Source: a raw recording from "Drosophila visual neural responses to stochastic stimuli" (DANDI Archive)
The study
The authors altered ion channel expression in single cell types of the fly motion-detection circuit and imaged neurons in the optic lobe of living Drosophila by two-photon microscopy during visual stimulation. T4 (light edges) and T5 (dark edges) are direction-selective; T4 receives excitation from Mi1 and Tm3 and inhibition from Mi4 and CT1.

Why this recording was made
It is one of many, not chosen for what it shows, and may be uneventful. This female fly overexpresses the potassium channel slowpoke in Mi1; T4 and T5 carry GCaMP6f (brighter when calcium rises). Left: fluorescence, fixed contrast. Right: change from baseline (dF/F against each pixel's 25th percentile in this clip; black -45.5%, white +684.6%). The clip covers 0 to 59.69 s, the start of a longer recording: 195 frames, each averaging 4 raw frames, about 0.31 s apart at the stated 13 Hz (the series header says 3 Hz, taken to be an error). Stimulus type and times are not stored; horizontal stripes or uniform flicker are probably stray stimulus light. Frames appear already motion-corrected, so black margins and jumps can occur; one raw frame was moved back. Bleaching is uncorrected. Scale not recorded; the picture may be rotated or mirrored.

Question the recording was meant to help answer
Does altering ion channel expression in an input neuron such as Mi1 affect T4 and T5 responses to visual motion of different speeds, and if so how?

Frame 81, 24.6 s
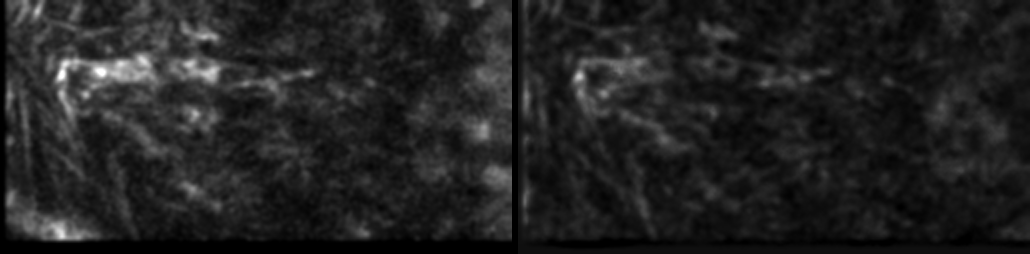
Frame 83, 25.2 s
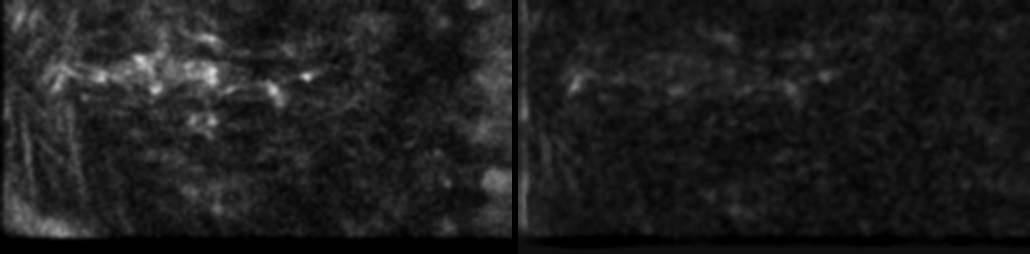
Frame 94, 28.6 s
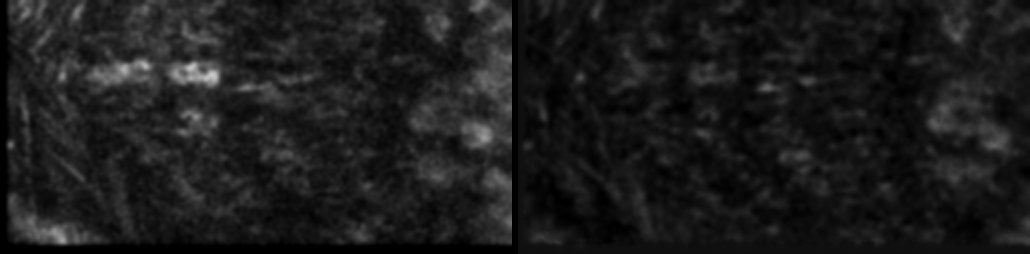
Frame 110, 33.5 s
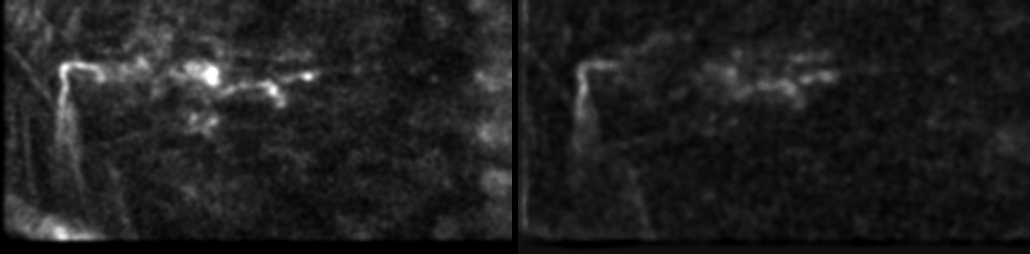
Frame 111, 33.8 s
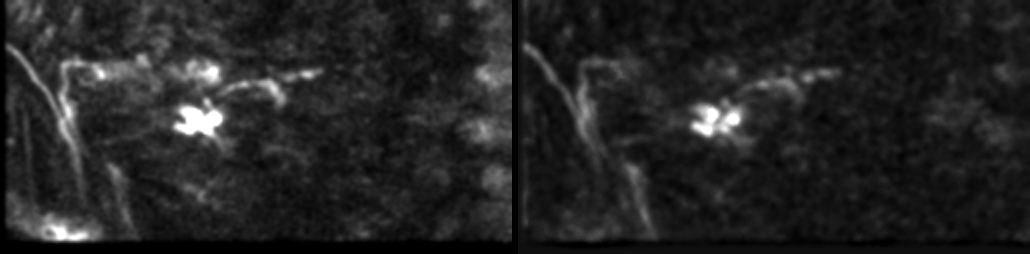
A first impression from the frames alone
Neighbouring T4/T5 sites differ in direction selectivity: the small cluster responds to one sweep direction, the long-standing cluster to both. Seen: the small cluster is traceable during the sweeps at 12 and 24 s but barely changes. It flares past the display limit at 33.8 s and again at 45.8 to 46.2 s, both in the opposite sweep direction. The long-standing cluster brightens in the 24 s sweep (24.6 to 24.9 s) and also at 33.5 s and 45.5 to 45.8 s. Known: single T4 and T5 cells prefer one direction, and axons with different preferred directions end in separate lobula plate layers. Inference: the long-standing cluster probably lies where terminals of two layers overlap in the plane. The other possibility is that some cells are less direction-selective, which would matter for Mi1 slowpoke. The small cluster shows that clear selectivity survives at one site at least.

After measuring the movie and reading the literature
Neighbouring motion-detector clusters differ; layering is likely
In one fly a small cluster of motion-detector endings responded far more to two downward than to one of two upward sweeps, while its neighbour contains parts with different preferences; known layering is the likely reason, because two other flies, one a control, show opposing bands, but this fly's own map does not repeat better than drift in depth would allow.

What speaks against the layering account comes first. Each sweep was seen once, there is no layer marker and no stimulus log. In this movie the pixel map of direction preference does not repeat better between sweep pairs than maps made from quiet periods, when only depth drift is at work: r 0.30 against 0.41, and 0.36-0.40 against 0.46-0.48 with plane-matched baselines. An earlier, more lenient shifted-map null had been passed.

T4 and T5 are the fly's local motion detectors. Their axons sort into lobula plate layers by preferred direction, a rule stated in PMC5582866 and imaged in PMC5047565. The first reader saw a small cluster answering one direction beside a cluster answering both.

Four complete waves cross the field, two upward and two downward in the picture. In four of the five flies with this timing the wave reverses between the pairs, so stimulus direction is a fair inference.

The small cluster rises strongly in 2 of 2 downward sweeps (at least 2.22 and 1.54). In upward sweeps it rises only 0.07 at 24 s but 0.68 at 12 s. It is therefore clearly selective in one pair and moderately in the other. An arbor passing in another plane contributes to the 12 s value, but the two were not separated.

The long-standing cluster is not one unit. Its outer part is larger for up than down in 2 of 2 pairs (0.79 v 0.26; 0.75 v 0.46), though the second pair has poor plane matching and only 9% of its pixels are strongly selective. Its inner block rises 0.91 and 0.78 in the downward sweeps. At 24 s it rises only about 0.4, within its quiet range, before an abrupt plane change; the larger values afterwards are not a clean sweep response. Its pixels do not divide by direction, so the reader's refutation test is met in part for the outer portion and not for the inner block.

Other flies support layering better than this one. Opposing side-by-side bands beat the quiet-window null in 2 of 5 other movies (0.51 v 0.40 in a Mi1-slowpoke fly; 0.82 v 0.26 in a control), marginally in a third (0.29 v 0.23), fail in a blurred Mi1-slowpoke fly (0.04 v 0.25), and could not be tested in one control. That fourth fly groups by order rather than direction, so polarity or speed cannot be excluded.

Because a control shows the clearest bands, no slowpoke effect is needed, and non-selective pixel fractions overlap between genotypes. The likeliest account, about 75%, is known layering, with depth movement and blended sites in the inner block. Four-frame averaging could add to that blending. Nothing here is established as new. The source paper was not readable.

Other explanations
1. Depth movement produces the both-direction response of the inner block, and part of the map. For: abrupt plane change at frame 82/83, similar plane at frames 34-44; quiet windows give map repeats as high as the sweeps. Against: sweep responses average 0.44-0.70 against 0.03-0.14 in quiet windows; inner +0.41 at frame 81 and about +0.4 at frames 91-92 at match 0.89-0.91; the outer rise precedes the jump. Contributor about 70%; sole cause of the small cluster's flares under 3%.
2. Several cells, strata or an axon blur together in the inner block. For: bands abut at x about 180-220; the hook brightens in 4 of 4 sweeps. Against: not resolved, left and right halves behave alike. About 60%, compatible with rival 1.
3. Weaker selectivity caused by Mi1 slowpoke. For: 15983017, same genotype, has no repeatable map. Against: fractions of pixels with |index|<0.2 overlap, 0.21, 0.19, 0.38 in 3 Mi1-slo flies against 0.24, 0.09 in 2 controls; that movie is blurred. About 5%; untestable here.
4. Edge polarity, speed or order, not direction, separates the sweeps. For: three flies answer the 24 and 46 s sweeps more weakly; 15983017 groups by order (0.34) rather than direction; in the main movie order gives up to 0.21. Against: the two clearest flies group by direction (0.51, 0.82 against 0.04, 0.32), and the small cluster flares in both down sweeps. About 12%.

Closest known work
Nearest: PMC5047565 (2016; opened). Calcium imaging of T4/T5 terminals; cardinal directions activate specific lobula plate sublayers, with non-selective overlap regions for diagonal motion. Same picture; differs in gratings and no channel manipulation.
PMC5582866 (Haag 2017; opened): T4/T5 subtypes project to four layers according to preferred direction.
PMC7069908 (review; opened): same rule, neighbouring motion-opponent layers.
PMC13211874 (2026; opened): moving edges assign single T4/T5 terminals to layers; blocking C2/C3 raises null-direction responses, so reduced selectivity after upstream manipulation is a known kind of result.
PMC8769539 (abstract opening only): T4/T5 population encodes global motion.
Left as new: nothing established.

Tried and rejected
Plain box averages: slow plane changes move baselines by tens of per cent. Rigid registration: fails at about 4-7 s (spurious -24 px); about 5 px or less during sweeps. Plane-matched baselines with two sets of excluded frames: small cluster and outer part keep their sign; inner values at 24 s move by up to 0.2. Left/right split of the inner block: no opposite pair. Pixel-index repeat within boxes: -0.52 outer, 0.13 lobed, 0.65 inner, inconsistent. Shifted-map null: main movie passes, but replaced as too lenient, since quiet-window pseudo-events show that drift alone gives higher repeats. Genotype comparison of non-selective pixels: overlaps, too few flies.

Could processing produce it? Averaging 4 raw frames (0.31 s) and 1 px smoothing blend sites and blur sweep timing, so mixed inner pixels could arise this way. Fixed contrast clips the small cluster at its peak, understating its selectivity. The 59.7 s excerpt holds one example of each sweep. None would create the small cluster's flares.

